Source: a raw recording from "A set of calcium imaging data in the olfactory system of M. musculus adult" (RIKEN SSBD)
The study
In vivo two-photon GCaMP imaging of sensory neurons, their axon terminals in glomeruli, and mitral/tufted (M/T) cells, comparing activity during nasal airflow and during odors at several dilutions.

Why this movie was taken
It is one recording of many, not chosen for what it shows, and may be uneventful. Olfactory bulb M/T cells (dendrites in glomeruli, inferred) express GCaMP3 (brighter when calcium rises) in a living, tracheotomized adult mouse. Artificial sniffing, one cycle per 0.6 s (inferred). Odor: "Hex" (hexanoic acid or hexanal) 1:100, for 12 s; onset was not recorded, and about 55 s is an estimate for the series. Both panels show the same 223 x 24 µm strip. Top: fluorescence, lightly smoothed. Bottom: dF/F against 48-53 s, 4 µm blur: black no change, red to yellow to white increase, blue to cyan decrease. 305 frames, each the mean of 3 scans, 0.092 s apart, 48.0-75.8 s of an 81 s recording. Detector offset is not subtracted; motion and bleaching are not corrected.

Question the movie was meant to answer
Does M/T calcium signal change around the odor exposure or with the sniff cycle, and if so where, when and in which direction?

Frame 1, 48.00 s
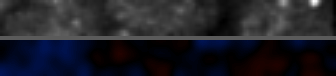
Mitral and tufted cells carry the output of the olfactory bulb, and the GCaMP3 here reports calcium in what are probably their apical dendritic tufts. Each tuft branches inside a glomerulus, where axons of sensory neurons sharing one odorant receptor release glutamate onto it. In other work, periglomerular and granule cells inhibit M/T cells, so an odor can raise or lower their firing, and airflow alone can pace them because sensory neurons respond to pressure as well as odor. The experiment keeps artificial sniffing constant and adds "Hex", asking whether M/T calcium departs from its airflow-driven baseline.

The strip holds three hazy, mottled patches of labelled neuropil separated by two darker gaps, plausibly neighbouring glomeruli and the poorly labelled tissue between them. The compact bright spots at the edge of one end patch may be thick dendrites cut across or small cell bodies.

The cells are probably at pre-odor baseline, about 7 s before the estimated onset. Calcium is close to its reference everywhere: the end patch away from the bright spots sits slightly below it, while parts of the other two sit slightly above. Differences this faint could be sniff-locked activity, noise or small movement, and one frame cannot separate them.

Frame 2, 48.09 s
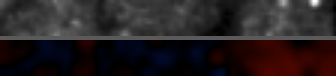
The M/T tufts are still probably in their airflow-driven baseline, and no odor response can be claimed from this step. In the patch beside the bright spots, calcium signal now sits about 6% above reference across most of the patch, where before only parts of it were raised. The opposite end patch has come back from slightly below reference to near it, while the middle patch has lost its small raised spots and is faintly low in places.

A rise shared across one patch is what common sensory input to a single glomerulus could produce, since its tufts receive the same axons. The step covers only about a sixth of a sniff, which GCaMP3 can follow: its fastest half-rise is roughly 35 ms at body temperature [PMC4630588]. A sniff-driven rise is therefore possible. Slight tissue movement or noise could do the same. Recurrence every 0.6 s, about six or seven frames, would favor sniff locking, although pulsation tied to the airflow could share that rhythm.

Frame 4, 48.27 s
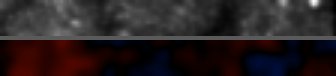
The M/T tufts are still fluctuating weakly around their airflow baseline, now out of step between glomeruli. In the end patch away from the bright spots, calcium signal rises about 7% above reference across most of the patch within one frame and stays raised in the next. In the patch beside the bright spots, the earlier rise fades over the same frames, and part of that patch ends slightly below reference. The middle patch stays mixed and near reference.

In other work, M/T cells differ in the sniff phase at which they peak, mitral cells more widely than tufted cells [PMC7378796], so such an offset could be sniff-driven. The loss of the rise beside the bright spots within about 0.2 s does not count against this, because GCaMP3 releases calcium with a half-time near 0.13 s at body temperature [PMC4630588]. Both changes also exceed the roughly 2% frame-to-frame scatter of a whole patch, which makes pure noise unlikely. A slight focus shift remains possible, and either swing needs to recur each sniff.

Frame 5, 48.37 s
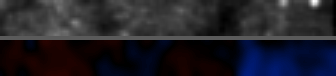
The M/T tufts beside the bright spots have now swung from slightly above their airflow baseline to slightly below it. Calcium signal there was raised across most of the patch at 48.09 s, was mixed by 48.27 s, and is now about 6% low across nearly the whole patch, with the dip starting sharply at the dark gap. Such a boundary fits a group of tufts sharing one glomerulus's input.

The decline takes about 0.28 s, roughly half a sniff, and runs in one direction through three frames, unlike random flicker. Falling calcium between sniff-driven inputs could explain it, perhaps helped by local inhibition, and GCaMP3 is fast enough to report it. The opposite end patch also weakens toward reference in this step, while the middle stays mixed, so a shift in focus would have to spare the middle glomerulus. If the sniff drives this swing, the patch beside the bright spots should rise again near 48.7 s.

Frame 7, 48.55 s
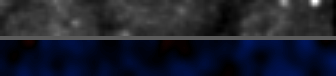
The M/T tufts in all three patches now sit slightly below their airflow baseline, as could happen when calcium falls between sniff-driven inputs. The tufts beside the bright spots lead: their calcium signal is lowest at 48.46 s and has partly recovered by 48.55 s. The opposite end patch, raised at 48.37 s, drops to about reference or just below within one frame and is low across most of its area by 48.55 s. The middle patch follows weakly, with one small raised spot left.

High-to-low swings of roughly 0.3-0.4 s in both end patches, offset by about 0.1 s, are compatible with a 0.6 s sniff and different preferred phases. Yet the faint dip also reaches into the poorly labelled gaps, so part of it is probably shared out-of-focus signal or airflow-linked tissue movement. The early recovery beside the bright spots fits the rise I expected near 48.7 s but does not establish it.

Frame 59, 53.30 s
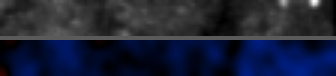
The M/T tufts of both end glomeruli follow the artificial sniff before odor. Beside the bright spots calcium rises and falls about 7% around its mean on every one of the roughly eight cycles since 48.55 s, with a 0.60 s period. Here it is near reference at 52.76 s, up across most of the patch from 52.85 to 53.03 s, slightly below by 53.12 s and clearly low at 53.21-53.30 s. The tufts of the opposite end patch swing about 4% at the same period and lag by only some 0.04 s, less than one frame; on this cycle they peak near reference at 52.94-53.03 s.

The rhythm largely stops at the dark gaps, and the middle tufts move only about 1%. That suits airflow-driven input which differs between glomeruli, as other work describes [PMC13116878]. It argues against a focus shift of the whole field, and there is no sideways tissue movement at this rhythm large enough to matter. A small local focus change cannot be excluded.

The low signal at 53.30 s is therefore a phase of the cycle, not odor-driven suppression, and precedes the estimated onset.

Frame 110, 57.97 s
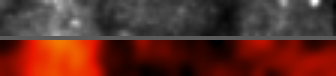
The M/T tufts of the two end glomeruli switch on very probably with the odor. In the patch away from the bright spots, calcium is only 4-5% above reference at 55.04 s, about 43% at 55.13 s and 65% by 55.41 s. It peaks near 65% on the next sniffs and falls only to about 30% between them, so each inhalation probably adds calcium before the last load has cleared. By 57.69-57.97 s peak and trough are slightly lower. The tufts beside the bright spots start within a frame or two but respond less, and their peaks build from about 23% at 55.32 s to 36% at 57.69 s, with troughs near 10%.

These peaks keep the baseline sniff phase of the tufts beside the bright spots, so odor enlarges sniff-locked input. The small lag between the end patches all but disappears, suggesting that strong odor drive pulls both glomeruli to the same phase.

The middle tufts gain only about 5% and stay flat. Out-of-focus light should pulse with the neighbours, so a weak input of their own may contribute. This selectivity, with sharp borders at the dark gaps, fits glomeruli of different receptors and argues against a focus shift as the main cause.

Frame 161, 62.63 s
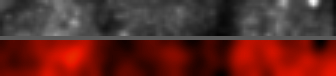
The odor response of the M/T tufts away from the bright spots adapts cycle by cycle, while the odor is still expected to be present. Their sniff peaks shrink from about 55% above reference near 58.2 s to 27% at 62.54 s, and calcium between sniffs drops further, from about 26% to 7-10%. The tufts beside the bright spots barely adapt, with peaks of 34% falling only to 30%: low at 62.17-62.27 s, sharply up by 62.36 s and peaking at 62.45 s. The opposite patch peaks about a frame later.

Bleaching or loss of odor from the airstream would not single out one glomerulus. Glomerulus-specific adaptation of sensory input is plausible: longer odor exposure reduces glomerular responses mainly through sensory neurons [PMC4585128], and adaptation can already be seen in the glutamate reaching M/T dendrites [PMC8059884]. Growing glomerular inhibition is another option.

The middle tufts begin to gain calcium, from about 7% near 61 s to 12% in the cycle around 62 s. They are highest at 62.27 s, when both end patches are low, so out-of-focus light cannot explain this phase. They may prefer another part of the sniff, although airflow-linked focus change remains possible.

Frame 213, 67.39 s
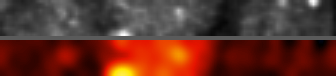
The middle M/T tufts become the most active, in two steps. From 62.63 to about 67 s their calcium climbs slowly, from roughly 10% to 20% above reference. A compact spot at their edge, perhaps a thick dendrite or small cell body, is clearly active by 63.8 s and about 40% up by 66.84 s. A weak sniff modulation of 2-3% runs about half a cycle out of step with both neighbours, supporting the different phase suggested at 62.27 s. Then, from 67.02 s, calcium surges across the patch, doubling to about 40% by 67.20-67.39 s.

The patch away from the bright spots keeps adapting: peaks fall to about 16%, and calcium between sniffs is back at reference by 67.02 s. The tufts beside the bright spots hold peaks of 26-31% until 66.66 s, then peak lower, at 21%, at 67.20 s.

The surge starts 12 s after the first patch switched on, the stated exposure length, so it is probably a response to odor removal. Mitral cells occasionally show off-responses [PMC4219419]. The earlier climb must have another cause, such as slowly growing excitation, which hexanoic acid can evoke as glutamate input [PMC8059884], or lessening inhibition. Release from inhibition with rebound firing is a guess. Focus drift explains the rapid patch-wide surge poorly.

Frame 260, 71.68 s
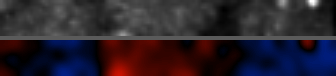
The M/T tufts pass through the middle glomerulus's largest response and then largely leave their odor state, about 4-5 s after the estimated offset. Middle-patch calcium keeps climbing to about 66% above reference at 68.30 s, as high as the first glomerulus reached at odor onset, and the compact spot exceeds 100%. It is down by half at 69.6 s and modestly raised, near 10%, from 71.14 to 71.68 s. GCaMP3 would clear with a half-time near 0.13 s [PMC4630588], so firing probably outlasts the odor, or dendritic calcium removal is slow. The reversal argues against lasting focus drift behind the peak. Its place after the estimated offset favors an off-response over a merely delayed one.

The tufts beside the bright spots also outlast the odor: sniff peaks of 16-22% continue to about 70.2 s, then shrink to a baseline-like rhythm, low at 71.14 s, slightly raised at 71.32-71.50 s and low again by 71.68 s. Airflow-driven input therefore probably persists without odor. The opposite patch has lost its odor response by about 69 s and now pulses weakly, by about 3%, at or slightly below reference. Mild after-odor inhibition is possible, but uncorrected bleaching could produce so small a deficit.

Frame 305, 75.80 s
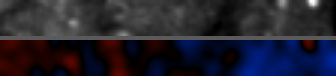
The M/T tufts have lost what the odor added, but the end glomeruli have not settled alike about 9 s after its estimated offset. The middle tufts have shed their late activation: calcium falls from about 9% above reference to near or slightly below it across most of the patch, with a weak residue along the edge facing the patch away from the bright spots. That slow decline fits fading activity and calcium clearance.

The patch away from the bright spots keeps a weak sniff rhythm of 3-4% throughout, around a mean slightly below reference. On the last cycle it is low at 75.34-75.43 s, then rises above reference by 75.71 s and remains patchily raised. A compact spot within it, perhaps a dendrite, also brightens from 75.53 s. Airflow input therefore persists here; a single rise above reference does not exclude a little bleaching.

The tufts beside the bright spots stay rhythmic too but sink: sniff peaks slide from about 6% above reference near 71.4 s to 4% below it in the last cycle, and the swing, about 5%, is smaller than the 7% before odor. Prolonged inhibition or reduced input could lower them. Bleaching alone would hardly shrink the swing by a quarter, but slow drift in depth remains possible.

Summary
Mitral and tufted cells receive sensory axon input within glomeruli, where local interneurons can inhibit them. Before odor (48-55 s), the tufts of both end patches rose and fell with the 0.6 s artificial sniff, by about 7% beside the bright spots and 4% in the opposite patch, which lagged by some 0.04 s. The middle tufts hardly took part.

At 55.0-55.1 s the opposite patch activates within a frame or two. The estimated onset was itself taken from such signals, so this is not independent support. Its sniff peaks stay near 65-68% above reference to about 56.5 s, then adapt to 16% by 67 s. The tufts beside the bright spots build to peaks of about 35% and barely adapt until 66.7 s. The middle tufts gain only about 5% at onset, climb slowly from about 62 s, surge at 67.1 s, 12 s after onset, and peak near 66% at 68.3 s. They have halved by 69.6 s and are near reference by 75 s. The tufts beside the bright spots keep enlarged sniff peaks until about 70 s and end below reference. Adaptation, off-responses and inhibition are plausible causes; none was measured.

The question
Yes. M/T calcium rises around the odor exposure, fastest and strongest in the end patch away from the bright spots (55.1 s, peak 68% at 56.5 s). It rises about half as much beside the bright spots, and late in the middle (67.1-68.3 s). Both end patches follow the sniff before odor; odor enlarges those swings and brings the two almost into phase. No clear decrease accompanies the odor; small deficits follow it in the end patches. The same onset order, adaptation, late middle surge and later deficits appear in three repeat trials. Unclear points are the exact valve times, how much of the weak baseline rhythm is local focus change, and whether the late deficits are inhibition, since no blank-air trial was available.

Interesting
1. The middle glomerulus activates in two steps, a slow climb during odor and a surge at 67.1 s. The repeats show the surge at about the same time, 67.1-67.4 s. Its 12 s delay from the first response matches the exposure length, so an off-response is likely, as mitral cells occasionally show [PMC4219419]; slowly growing glutamate input [PMC8059884] could explain the climb. I am confident of the timing, not the cause. Varying odor duration would show whether the surge follows onset or offset; imaging its sensory axons and blocking GABA receptors would locate the cause.

2. In the end patch away from the bright spots, calcium between sniffs falls from about 31% at 56.4 s to 2% by 65.4 s, while sniff peaks of about 19% persist; its neighbour beside the bright spots barely adapts. Sustained drive may adapt faster than inhalation-locked drive, although smaller loads would also clear sooner. The pattern is secure; imaging glutamate at the tufts or recording spikes could separate these.

3. From about 62 s the middle tufts pulse weakly, about half a sniff out of step with both neighbours, in this trial and the repeats. Lateral inhibition from the active neighbours or a different sniff phase could produce this. Confidence is moderate, because the swing is only 2-3%; aligning many sniffs, motion correction and silencing one neighbour would test it.

